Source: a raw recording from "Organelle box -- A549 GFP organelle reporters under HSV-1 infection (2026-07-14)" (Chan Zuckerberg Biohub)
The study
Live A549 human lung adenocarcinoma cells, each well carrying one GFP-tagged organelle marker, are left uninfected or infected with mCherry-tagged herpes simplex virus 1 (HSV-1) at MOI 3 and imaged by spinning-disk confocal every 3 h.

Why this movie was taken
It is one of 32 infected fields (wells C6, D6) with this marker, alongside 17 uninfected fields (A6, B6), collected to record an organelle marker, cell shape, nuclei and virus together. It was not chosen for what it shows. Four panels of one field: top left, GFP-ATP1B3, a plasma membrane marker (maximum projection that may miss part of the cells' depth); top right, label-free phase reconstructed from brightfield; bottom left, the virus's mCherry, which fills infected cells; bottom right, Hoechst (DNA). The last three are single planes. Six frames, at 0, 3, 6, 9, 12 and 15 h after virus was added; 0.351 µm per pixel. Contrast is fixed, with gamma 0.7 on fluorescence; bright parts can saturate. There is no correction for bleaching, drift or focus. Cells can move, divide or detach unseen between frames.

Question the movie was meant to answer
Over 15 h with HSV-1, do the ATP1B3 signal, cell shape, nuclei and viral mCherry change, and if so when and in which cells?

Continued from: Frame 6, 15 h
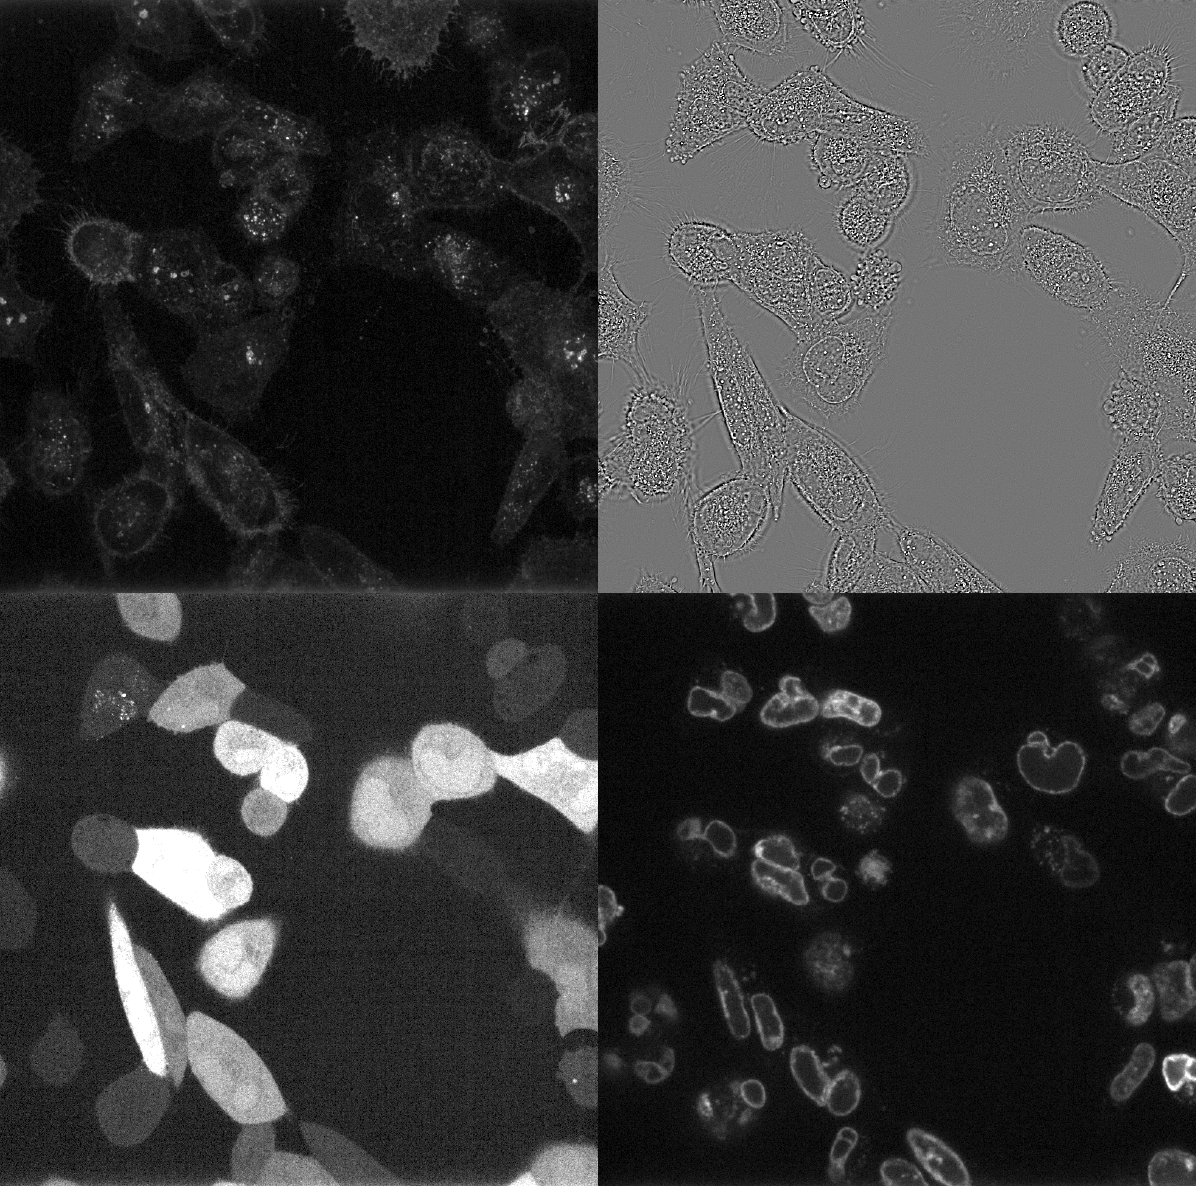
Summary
HSV-1 delivers its genome to the nucleus, where transcription and DNA replication remodel chromatin while the cytoplasm and cell surface change. At 0 h, A549 cells formed a nearly continuous sheet outlined by ATP1B3, the Na⁺/K⁺-ATPase subunit that helps the pump reach the surface. By 3 h cells had begun retracting, and by 6 h they were separating and several nuclei had become indented or lobed. Reporter was a bare trace in one cell at 3 h, clear in that cell and a trace in at least three others at 6 h. About fifteen were positive at 9 h; about half the nuclei in view lay in positive cells at 12 h and nine in ten at 15 h. Hoechst marked a rim around a hollow lobe in the first positive cell at 6 h and in many nuclei later, probably chromatin displaced by viral replication compartments, as described in other HSV-1 infections [PMC6832731]. Cells rounded, narrowed or blebbed, though some remained attached. ATP1B3 left shared contacts and its surface haze fell to about a quarter, leaving fewer but prominent puncta. Staggered reporter onset could reflect virus dose, slow first infection or local spread, which these frames cannot separate.

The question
All four change, and comparison with three uninfected fields ties most of the change to infection. Shape changes first (3 h, clear by 6 h), in reporter-negative cells as well as cells that later become positive; uninfected fields instead spread and close their gaps. Several nuclear outlines deform by 6 h, and hollow, rimmed nuclei become common at 9–15 h, especially in strongly positive cells, while they are almost absent without virus. Viral mCherry goes from background (0 h) through a trace (3 h) to one clear cell (6 h), about fifteen (9 h) and most cells (15 h). ATP1B3 contact outlines weaken from 3 h; surface haze falls to about half at 6 h and a quarter at 15 h, against 64–83% at 15 h in uninfected fields, so bleaching explains only a minor part. Timing is resolved only to 3 h, and other components of the inoculum are not excluded.

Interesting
Retraction can precede reporter. The fringed, rounded cell was negative at 9 h, faint at 12 h and stronger at 15 h. Early viral proteins, or another component of the inoculum, could loosen adhesion; the order is clear, the cause uncertain. Compare UV-inactivated virus, and stain for ICP4 with a focal-adhesion marker.

ATP1B3 dims in step across the field rather than with each cell's reporter: haze is already halved at 6 h, when nearly all cells are reporter-negative, and at 15 h it is similar in weakly and strongly positive cells. Turnover under viral shutoff of host protein synthesis, or retrieval from the surface, could begin before reporter appears; HSV-1 lowers many host proteins, most extensively late [PMC7539533]. Changes in cell thickness also affect the haze. Test with surface ATP1B3 labelling, a pulse-chase of the tag and a vhs-deficient virus.

Separate lobes of abnormal nuclei each become hollow rings at 9–15 h, notably in the round neighbour of the brightest cell. Each lobe might support viral replication, or swelling might empty them all. The rings are clear, their contents unknown. Test with ICP8 staining, EdU labelling of viral DNA and a lamin marker.

